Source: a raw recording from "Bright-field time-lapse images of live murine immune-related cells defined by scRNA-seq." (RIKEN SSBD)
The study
Single live mouse cells were filmed in bright field, then isolated by an automated cell picker and profiled by single-cell RNA sequencing, which gave each cell its type. One set covers three cell lines (T cell, leukemia, hematopoietic progenitor), apparently imaged as a mixture (inferred from the file name); another covers primary blood CD4+ T, CD8+ T and B cells.

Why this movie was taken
It is one of many single-cell recordings pairing label-free images with a sequencing-based identity; it was not chosen for any event and may be uneventful. This cell was typed as the hematopoietic progenitor line. No treatment, stimulus or control is recorded; medium, temperature and substrate are unknown. Nikon Ti2-E, 20x objective, one focal plane, 30 frames 1 min apart (0 to 29 min). Grey level is optical contrast and depends on focus; there is no reporter. The field is a 32 x 32 µm crop, enlarged 4x (0.08 µm per pixel as shown; original 0.32), with fixed contrast and no averaging. The crop appears re-centred on the cell in each frame (inferred), so travel cannot be measured.

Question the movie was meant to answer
What do the outline, size and internal texture of this cell look like over 29 min, and do they change?

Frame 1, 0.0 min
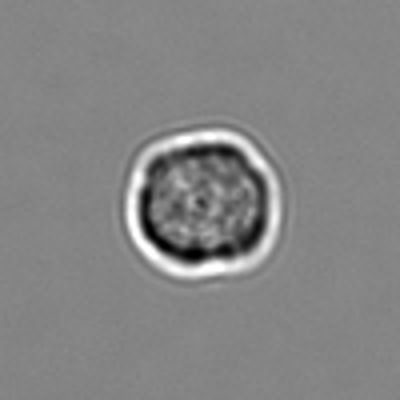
This hematopoietic progenitor is suspended or only weakly attached, and it holds a compact, nearly round form about 11-12 µm across at its bright rim. Progenitor lines like this usually have a large nucleus, with a thin shell of cytoplasm carrying mitochondria, vesicles and many ribosomes. Beneath the membrane, an actomyosin cortex pulls inward against the internal osmotic pressure. That balance rounds the cell, and local changes in cortical tension or membrane attachment can produce dimples, ruffles or blebs within a minute or so.

Here the outline is gently lobed rather than a perfect circle, with a shallow notch on one side and flattened stretches elsewhere, so the cortex is probably not uniformly tensed. No protrusion, uropod or cleavage furrow shows that the cell is polarised or dividing. The continuous refractile edge and quiet surroundings fit an intact, probably living cell. The interior is finely mottled, likely organelles and chromatin overlapping in one focal plane; no nuclear border can be drawn, and the small dark central spot cannot be identified without a label.

With no stimulus recorded, the movie tests how far the unprovoked cell keeps its size, outline and texture over 29 minutes. A single frame cannot say whether the notch is lasting or a passing deformation.

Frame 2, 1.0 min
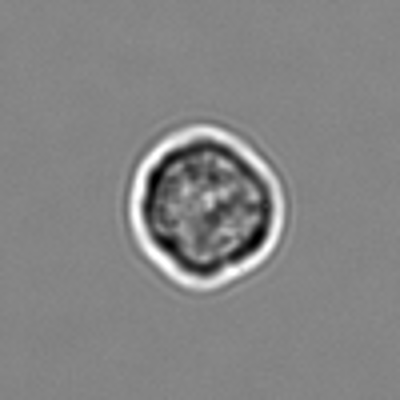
The progenitor is reshaping its surface within a minute: the rounded, lobed outline has become a blunt diamond, about 1.3 µm longer along one axis and almost unchanged across the other. A broad bulge now stands close to where the notch was, flanked by flatter or slightly indented stretches, so that notch was not a fixed feature. Probably the actomyosin cortex relaxed in some places and tightened in others, letting cytoplasm shift into the softer region without the cell needing to gain volume. The bulge is wide and contains the same mottled texture as the rest of the cell, unlike a fresh bleb, which usually starts as a clear, smooth dome.

The interior has also rearranged, and the dark central spot can no longer be matched with confidence. Organelle movement could do this, but a loosely held cell that rolled or changed focus would show a new outline and texture too. One step cannot separate these, and the single bulge does not establish polarity.

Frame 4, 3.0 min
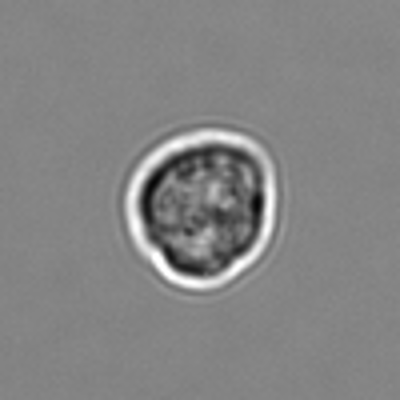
The progenitor keeps remodelling its surface while its contents turn, and its deformations last only about a minute or two. The broad bulge smoothed out by 2 min, when a smaller lobe with a notch beside it stood on the opposite side. By 3 min that lobe had softened into a broad corner a little farther round, and a blunt lobe with a notched shoulder had formed roughly where the first bulge was. The cell stays about 12-13 µm across at its outer edge, so it is probably redistributing cytoplasm rather than swelling or shrinking. Myosin pulling unevenly on the cortex would produce this: tense stretches draw inward, softer ones yield, and actin turnover then evens out the difference.

Between 2 and 3 min the mottling keeps its pattern but turns by about 30-35° in the focal plane. A whole cell that is barely attached would turn like this; a nucleus turning inside it is possible too. Such a turn may have carried the 2 min lobe to the new corner, but it cannot bring that lobe to the opposite side, so the notched lobe at 3 min is probably a new deformation. The lobes do not build up at one site, which argues against a stable front or rear so far.

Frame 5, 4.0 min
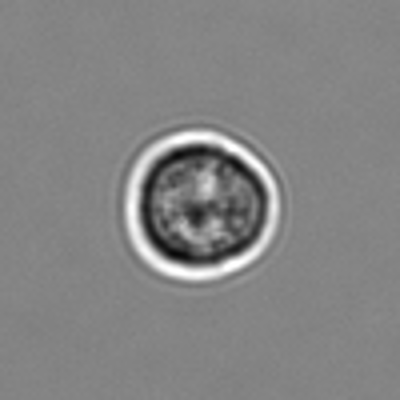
The progenitor has pulled its lobe back in and rounded up, as expected if the cortex regained tension where it had yielded. The blunt lobe and its notched shoulder are gone within one minute. The cell shortened by about 1 µm along that axis and widened by about 0.4 µm across it, to about 12 µm each way, so cytoplasm was probably pushed back into the body with little change in volume. Rounding is incomplete: one flank has flattened, leaving a low, blunt corner beside it, so tension is probably still uneven.

The even dark band now lining the edge fits a smoother, rounder margin, though a small focus shift could add to it. Two pale patches on either side of the centre lie roughly where similar ones lay at 3 min. If they are the same structures, they argue weakly against a large roll, but a tilt that hid the lobe remains possible. The dark patch between them cannot be identified.

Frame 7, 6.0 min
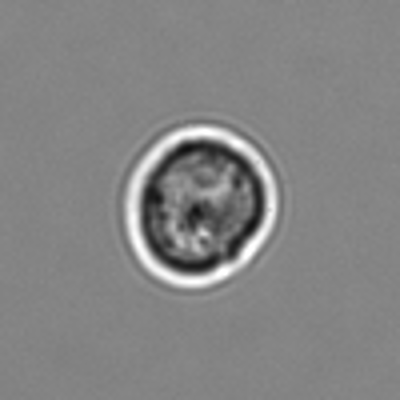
The progenitor is drawing in one flank while becoming oval, even as its contents turn. The corner left at 4 min had softened by 5 min, so the cell came close to round then. Over the same two minutes a faint flattening on a neighbouring flank, already present at 4 min, grew into a shallow indentation ending in a small notch. The opposite flank also flattened by 6 min, and the cell lengthened to about 13 µm in one direction while staying about 12 µm across.

Local myosin contraction could pull these flanks in and push cytoplasm toward the rounded ends, with no need for a volume change; in other rounded cells, induced to contract by microtubule loss, myosin and active RhoA gather at such inward folds (PMC2705188). The indentation is one-sided and too shallow to suggest a cleavage furrow.

The mottling keeps its pattern from 4 to 6 min but turns by about 30° in the focal plane, in two similar steps. The dark patch hardly moves because it lies near the centre of the turn. The indentation does not travel with the contents. Either the whole cell turned and tension kept re-forming on the same side, or the nucleus and cytoplasm turned beneath a stiller cortex; without a surface mark these cannot be separated.

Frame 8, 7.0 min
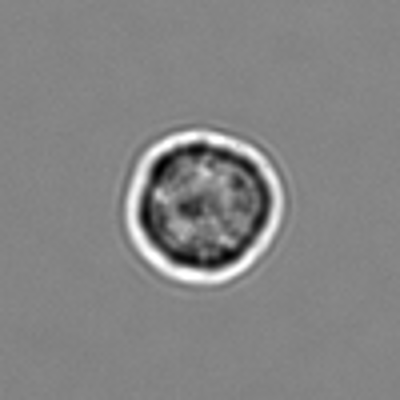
The progenitor has released its drawn-in flank and rounded up again, so the tension there was only slightly longer-lived than in the earlier lobes. The notch that built up to 6 min is gone within one minute, leaving that flank nearly straight, while the cell has shortened from about 13 to 12.3 µm and widened slightly to about the same. Cytoplasm probably flowed back as local myosin pull eased, with no clear need for a volume change.

The cortex has not become uniform: several flat stretches meet at blunt corners, and a shallow dip has appeared on the flank roughly opposite the old notch. Contraction is probably now spread over several weak patches, with no sign of a stable front or a furrow.

A small dark spot near the edge keeps nearly the same position, but the dark central patch has shifted by about 1 µm and the mottling around them has changed. This favours deformation only weakly: the interior gives no clear direction of turn here, and a small tilt, organelle movement or focus change could each contribute.

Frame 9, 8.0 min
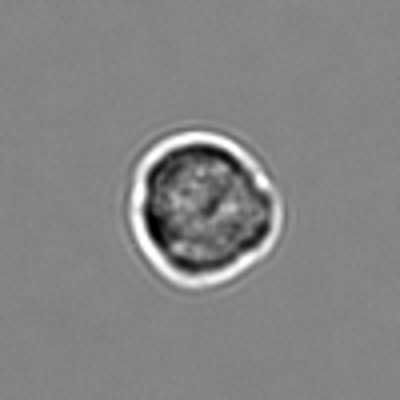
The progenitor is pinching its cortex on both sides of one end, leaving a broad, blunt lobe about 5-6 µm wide between a sharp notch and a shallower indentation. The nearly straight flanks of a minute ago have drawn in, yet the cell is no longer overall, at about 12-12.5 µm in each direction. The lobe therefore stands out mainly because its neighbours retracted, probably through local myosin contraction, rather than because actin pushed a new front outward. A shallow dip on the opposite flank shows that uneven tension is not confined to this end.

Mottled cytoplasm continues into the lobe, unlike a fresh, clear bleb. Its rim is thinner and fainter, perhaps because that edge is lower or tilted out of focus. The indentations lie off-centre and cut off only a small part of the cell, so they do not suggest division.

The dark central patch is now narrower and displaced, and the smaller spot can no longer be matched, so a partial roll is again possible.

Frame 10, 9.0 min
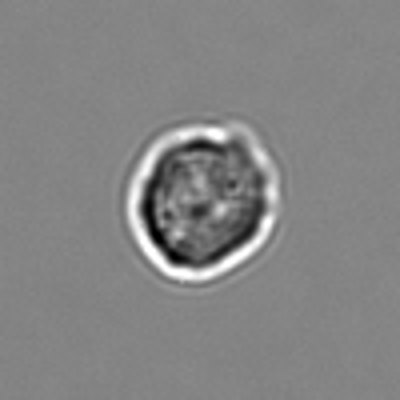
The progenitor has lost its broad end lobe and raised a smaller one about 6 µm along the edge, so the weak stretch of cortex has shifted or spread. The two indentations that framed the old lobe have smoothed out or straightened. A sharp new notch now borders a bump about 2-2.5 µm wide, and the flank beyond it is gently scalloped. The opposite side has drawn to a blunt point, so the cell now measures about 13.4 by 11.8 µm, its longest so far. Its outline area has changed little over the last few minutes, so it has probably redistributed cytoplasm again.

This bump looks more bleb-like than the earlier lobes: its rim is faint and its interior is paler and smoother. Internal pressure may be pushing membrane out where the cortex has thinned or detached, but without an actin or membrane label a small ruffle, or an edge tilted out of focus, remains possible.

The dark central patch is rounder, yet a bright spot still lies beside it, which weakly argues against a large roll. A partial roll could still have carried the lobe around.

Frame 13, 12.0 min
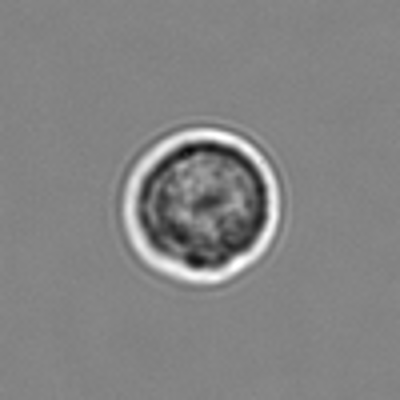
The progenitor has resolved its bleb-like bump, rounded up, then begun deforming on the roughly opposite side. By 10 min the sharp notch had given way to a broader, blunt lobe with a continuous but still pale rim and mottled contents. If the bump was a bleb, actin and myosin probably rebuilt a cortex beneath its membrane and pulled it in; blebs in other cells retract over 1-2 min (PMC4632591), which fits. A brief ruffle or tilted edge would look similar.

By 11 min the cell was nearly circular with an evenly bright rim, about as round as at 5 min, suggesting that cortical tension had evened out. By 12 min two shallow indentations frame a low lobe about 4-5 µm wide, though the outline as a whole is still close to a circle. The cell remains about 12.5 µm across, so local contraction beside the lobe probably shifted a little cytoplasm, without clear swelling or shrinkage.

The dark patch at the lobe's base cannot be identified, and the central patch blurred and changed shape, so rolling remains possible. The changing sites still give no stable polarity.

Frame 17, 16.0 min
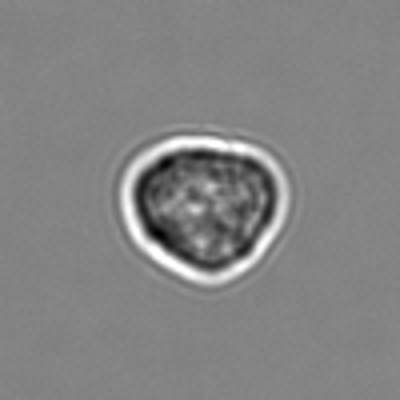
The progenitor has gone from compact to a blunt, three-cornered shape, with the largest single-minute elongation so far. By 13 min the low lobe had flattened and a shallow indentation had appeared on a neighbouring flank. That indentation was gone by 14 min, leaving a compact cell about 12 µm across with several flat stretches and an outline area about 6% smaller than at 12 min. By 15 min a sharp notch bordered a tapering end; within another minute the notch had opened into a nearly straight flank, and the cell had lengthened to about 13.4 µm while staying about 12 µm across.

Uneven myosin tension probably straightened the flanks and pushed cytoplasm into the corners. The outline area rose by about 8% in that last minute, so this was more than a rearrangement within the outline; the cell may have stood taller at 13-15 min and then flattened, which needs no volume change, but height is not measured. The area now is close to that of the 11 min near-circle. The tapering end lies near the 12 min lobe but re-formed after that edge had flattened, so it is not yet evidence of lasting polarity.

One dark internal patch stays put from 13 to 14 min, favouring deformation then; its loss by 15 min leaves rolling or refocusing possible.

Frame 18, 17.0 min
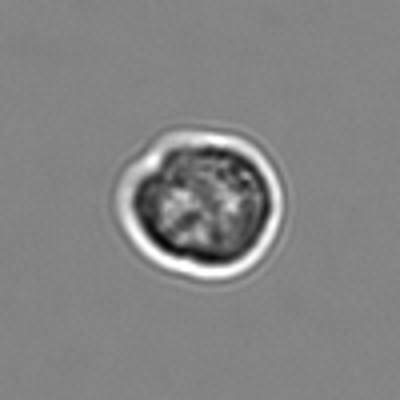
The progenitor has smoothed out its three-cornered form and put a sharp notch into one shoulder, and its contents have turned as a unit. Two of the blunt corners have rounded into one continuous arc, yet the cell is still about 13.1 µm long and 11.7 µm across, so it has reshaped its edge without clear shrinkage or a return to a circle. Cortical tension probably evened out along the arc while myosin pulled inward at the notch, on a flank that was only flattened a minute ago.

The mottling matches the 15 min pattern turned by about 65° in the focal plane, so it has not simply been reshuffled. The long axis has kept its direction since 16 min, so the shape was not carried around passively with the contents: the cell probably turned while its cortex deformed anew, or its nucleus and cytoplasm turned inside. Such a turn would bring the 15 min notch to within about 2 µm of this one, so the same weak stretch may have folded twice; no notch bridges the two at 16 min.

The edge on either side of the notch is paler and more diffuse, as it was around the 8-9 min lobes, so membrane there may be bulging or lying at another height. A much shallower dent lies on the far flank, but the pair is too unequal and off-centre to suggest a cleavage furrow.

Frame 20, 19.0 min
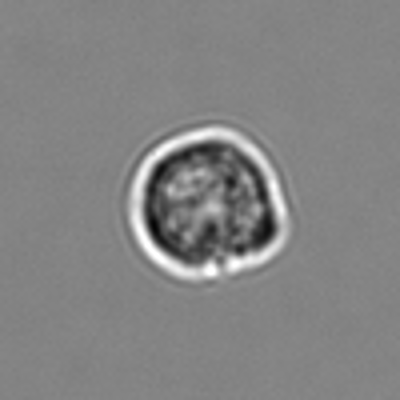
The progenitor has released its shoulder notch, kept turning, and then folded its edge sharply at a new site. By 18 min the notch was gone and the rim was even, but the cell had not rounded: it was about 12.8 by 11.5 µm, with blunt corners and a long flattened flank. By 19 min a cleft had opened on an edge that was slightly pointed a minute earlier, so it is not simply the 17 min dent deepening. Beside it the cell bears a broad lobe with a fainter rim, again suggesting contraction next to a softer or tilted stretch of cortex.

For about 1 µm the bright rim is interrupted, with a dark speck between two bright beads. A tight membrane fold bending the light is likely; a small vesicle or particle is possible. The cell shows no collapse or leakage that would suggest rupture, and the cleft is too one-sided to suggest division.

Between 17 and 18 min the mottling turned by about another 50° in the same direction, and the granule-like spots near the edge moved with it. The contents have therefore turned by nearly a third of a circle since 15 min. From 18 to 19 min they can no longer be matched, so a tilt or refocus may have accompanied the cleft.

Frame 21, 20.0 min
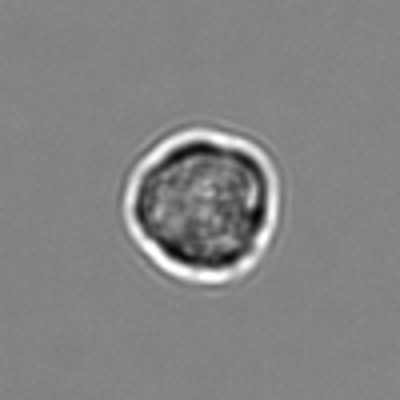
The progenitor has opened out its cleft and drawn in the lobe beside it, restoring a continuous rim and a compact body about 12.3 µm across both ways. Recovery within one minute, with no size loss or leakage, fits a temporary membrane fold better than rupture. The dark speck and bright beads vanished with it, so they were probably optical effects of the fold, though a particle could have detached or rolled out of view.

Cortical tension has not evened out. Shallow dents and flat stretches now alternate with low, broad bulges around much of the edge, so myosin is probably pulling at several weak sites instead of one strong one.

The interior has become finer and more even, and the earlier dark patches cannot be matched. A bright arc about 2 µm long now lies just inside one flank; it could be a nuclear edge, an organelle or a membrane fold. Because texture changed throughout the cell, a roll or refocus may have helped hide the cleft.

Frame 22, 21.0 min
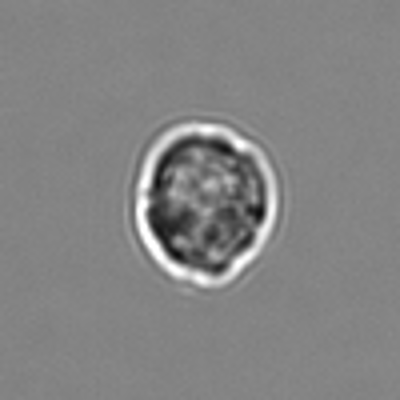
The progenitor is squeezing in across one axis and lengthening along the other, turning its many low dents into an oval with a few sharper folds. In one minute it narrowed from about 12.5 to 11.5 µm and lengthened to about 13.2 µm. The outline area is therefore nearly unchanged, which fits cytoplasm pushed toward the ends by uneven myosin tension, without clear volume loss. The shallow dent on one shoulder has probably sharpened into the notch now close by, and a blunt tip about 2-3 µm wide has formed between two indentations at one end. A small kink in one flank has no matching dent opposite, so there is no cleavage furrow.

A dark spot near the other flank, with a fainter trace of the bright arc beside it, stays in nearly the same place, so the arc is probably an internal structure. These two marks favour deformation, but the rest of the mottling cannot be matched to 20 min. The new dark patches in the half nearer the tip could be shifted organelles or changed cell thickness, and a tilt or focus change remains quite possible.

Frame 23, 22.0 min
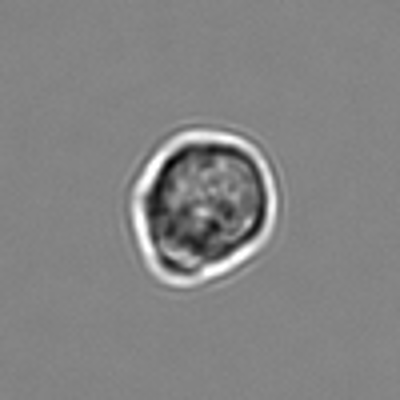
The progenitor appears to have turned by about 30° while it continued to squeeze inward. The blunt tip at one end has been replaced by a rounder lobe about 4 µm wide, farther round the same end, with a long, nearly straight flank behind it and a small step in the edge beside it. The cell is still about 13 by 11 µm, but its long axis has swung toward the lobe. The outline of a minute ago fits this one closely if turned by about 30°; the mottling also fits best turned by about as much, and the bright internal arc has moved roughly 2 µm the same way.

A loosely held cell turning in the focal plane is therefore the simplest reading of the shift. Local change was added to it: the lobe is broader than the tip was, the shoulder notch has smoothed into an even arc, and a kink remains in one flank. Myosin tension could have redistributed cytoplasm in this way, with no clear volume change.

A pale band now crosses the lobe's base; it could be an internal boundary, organelles or a membrane fold. The dark spot near the arc is no longer distinct, so a slight tilt or focus change remains possible.

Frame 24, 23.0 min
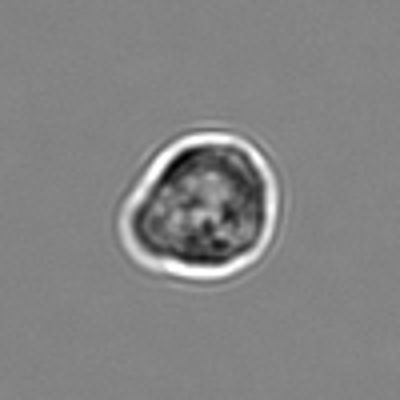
The progenitor has carried its lobe farther along the edge, the same way for a second minute. The flank between the old lobe and the kink, nearly straight at 22 min, now bulges outward as a broad lobe about 5-6 µm wide. The small step still marks its trailing side, about 2-3 µm farther along, and the kink has become a shallow dip at its leading side. The flank left behind has drawn in, and the cell is still roughly 13 by 11-12 µm, with no clear volume change.

The whole outline again fits its previous form turned, now by about 35°. The mottling fits best with a smaller turn of about 15-20°, though less surely; bright and dark marks near the centre move little, but a turn about the centre would barely shift them. So part of the lobe's travel is probably the cell turning, and part may be a yielding stretch of cortex moving over the surface. Waves of cortical contraction travel around mouse embryo cells with periods of 80-150 s (PMC8982894), so something similar is possible, but mottled contents do not suggest a fresh bleb.

The bright arc and the pale band at the lobe's base are gone, so a small tilt or refocus may contribute.

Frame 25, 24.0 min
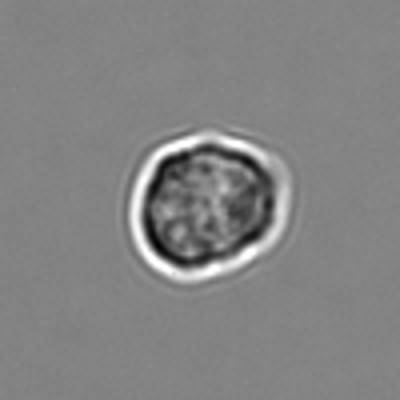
The progenitor has drawn in its broad lobe and let the opposite end of the cell yield instead. The step and dip that framed the lobe no longer stand out. A low, wide bulge with a fainter rim now spans the far end, between a sharp step on one shoulder and a shallow dent on the other side. The long axis has kept almost the same direction, at about 13.4 by 11.6 µm, so the cell has in effect changed ends along one axis. Myosin tension over the old lobe could push cytoplasm back through the body toward a softer far side. The outline area rose by about 5%, which a slightly flatter cell would explain without swelling.

This jump is much larger than the previous two shifts and does not support a lobe travelling steadily around the edge. A blunt corner elsewhere also shows that tension remains patchy, without a stable front.

The mottling partly keeps its arrangement, with at most about 20° of turn in the opposite sense, so a half-turn in the focal plane did not simply carry the lobe across. A tilt or focus change may still have altered the dark patches and added the thin pale arc inside the new bulge, which could be an internal boundary or an optical fringe.

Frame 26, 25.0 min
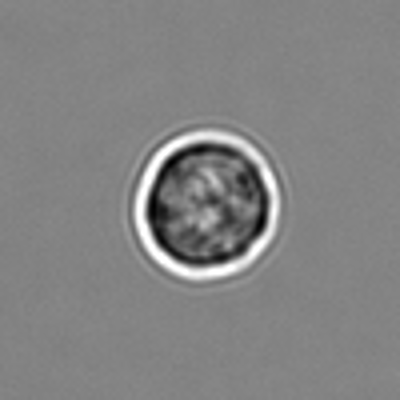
The progenitor has pulled in its wide bulge and become nearly circular, probably because cortical tension evened out and the actomyosin layer re-formed where it had yielded. The cell shortened from about 13.4 to 11.9 µm along the bulge's axis but stayed about 11.7 µm across. Unlike several earlier shape changes, this retraction had no matching widening: the outline area fell by about 8% in one minute, to its smallest so far and about 10% below the near-circle at 11 min. Cytoplasm may have moved upward as the cell became more spherical, which would reduce its outline without volume loss; height is not measured here.

The faint rim over the bulge is now bright and continuous, and the shoulder step and blunt corner are gone. A flattened stretch and a small dent remain on the bulge side, the dent near the previous one, so tension is not fully uniform.

The pale arc is gone, and the new bright streaks and dark spots cannot be matched. Organelle movement, rolling or refocusing could explain this, and a roll could also have hidden part of the bulge.

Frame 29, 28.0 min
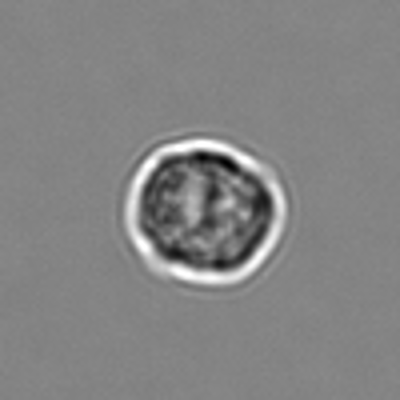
The progenitor has broken its near-circular balance again and swapped its long axis within two minutes. By 26 min one flank flattened and the cell stretched to about 12.7 by 11.4 µm. By 27 min it was compact, about 12 µm across, with a shallow dent in a neighbouring shoulder. By 28 min it had lengthened nearly at right angles to the first stretch, to about 12.9 by 11.8 µm. Shifting myosin tension could move cytoplasm this way without clear volume change, and argues against a lasting axis.

Flat stretches now meet at blunt corners, and two shallow indentations lie roughly opposite each other. The rim beside each is faint and smeared, probably membrane bulging or tilted out of focus. Neither cuts deeply, so this is not evidence of a cleavage furrow.

A dark patch at one flank drifts along the edge by about 1 µm from 26 to 28 min, and the rest of the mottling cannot be matched between these minutes. Deformation and partial rolling therefore cannot be told apart here. The pale central band, about 4 µm long, is new; it could be a nuclear fold, a gap between organelles or a focus effect, and cannot be called a chromosome plate.

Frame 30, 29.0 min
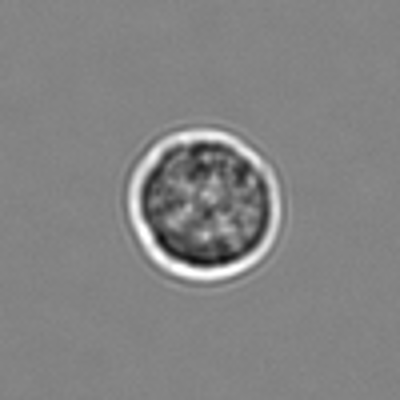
The progenitor ends the recording by rounding up again, probably as cortical tension evened out after another brief deformation. In one minute it shortened from about 12.9 to 12.0 µm and widened from about 11.8 to 12.1 µm, as expected if cytoplasm moved back from the ends with little volume change. The indentation on one flank has smoothed into an arc and its smeared rim is continuous again. The opposite one remains as a shallow dip on the shoulder, so tension is still slightly uneven. With one dent gone, a furrow is even less likely.

The pale central band has given way to scattered mottling, so it was not a lasting structure in this plane; tilt, focus or organelle movement could each have removed it.

Over 29 min the cell repeatedly deformed and recovered without division or stable polarity. Its outline area rose and fell by up to 8% between frames and averaged about 4-5% less in the last nine minutes than in the first thirteen; a slightly taller cell or a slight shrinkage could each explain that. The contents turned in the focal plane more than once. Active cortical remodelling fits the changes best, but turning explains part of them, and with no label myosin's role remains inferred.

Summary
This hematopoietic progenitor behaves like a soft, pressurised body under a restless cortex, and it also turns. Its actomyosin layer probably pulls unevenly: tense stretches draw in, softer ones bulge, and cortical turnover then evens out the tension. In other rounded cells, induced to contract by microtubule loss, myosin and active RhoA gather at such inward folds (PMC2705188); neither is labelled here. The cell began gently lobed with one notch (0 min) and made lobes that mostly vanished within one or two minutes (1-4 min). One flank indented more slowly (4-6 min) and released by 7 min. Paired indentations framed a lobe at 8 min, a smaller, bleb-like bump followed at 9 min, and the cell was nearly circular at 11 min. It then stretched into a blunt triangle (16 min), notched one shoulder (17 min), and opened and closed a sharp cleft (19-20 min). At 21-23 min it became oval and its lobe swung along the edge, probably in part because the cell turned. At 24 min the opposite end bulged instead; by 25 min the cell was nearly circular with its smallest outline. It changed its long axis between 26 and 28 min and ended rounded, with a shallow dip (29 min).

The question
The movie partly answers the question. The outline clearly changes, from near-circular (5, 11, 25 min) to three-cornered (16 min), notched (17, 19 min) and oval (21-22 min), with repeated recovery. The cell starts and ends about 12 µm across and mostly spans 11-13.5 µm. Its outline area ranges from 109 to 123 µm² and averages about 4-5% less in the last nine minutes than in the first thirteen. Volume remains unknown because height was not measured, so this small decline could be a taller cell or slight shrinkage. The interior rearranges, and part of that is turning: its pattern turns in the focal plane by about 30° from 2 to 3 min, about 30° from 4 to 6 min and nearly 120° from 15 to 18 min. At 4-6 and 16-17 min the outline did not turn with it, which favours real reshaping of the edge then. Elsewhere organelle movement, tilt and focus cannot be separated. No division or lasting polarity is visible. Another progenitor of the same line showed similar shallow lobes, while a third kept a larger protrusion, so this cell's behaviour is not unique but does not stand for the whole line.

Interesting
1. The cell alternates between lobed and rounded states, with near-circular forms at 5, 11, 25 and 29 min. This could reflect recurring cycles of cortical tension or unconnected fluctuations. I am fairly confident of the alternation, but not of any rhythm, since one-minute sampling misses faster steps. Imaging every few seconds with actin and myosin reporters, with and without myosin inhibition, would test this.

2. The contents turn as a unit, and the edge sometimes follows and sometimes does not. From 21 to 23 min the lobe, the outline and probably the interior swung the same way, as a turning cell would, although a contraction wave travelling around the surface could add to it. At 15-18 min the interior turned while the long axis stayed put from 16 to 17 min, so the nucleus may turn inside, or the cortex may keep re-forming its shape. Confidence is high for the turning at 15-18 min, moderate at 21-22 min, low for its cause. Fast 3D imaging with fixed surface and nuclear landmarks would separate these.

3. Paler rims accompany notches more than chance would give (clearest at 8-9, 17, 24 and 28 min), and the 19 min cleft reversed within one minute. Membrane may bulge where cortex has detached beside contracting patches. Most of the palest stretches lie on one side of the field, however, so uneven illumination or tilt probably contributes. Confidence is moderate for the association, low for the cause. Membrane and F-actin labels with z-stacks would test it.

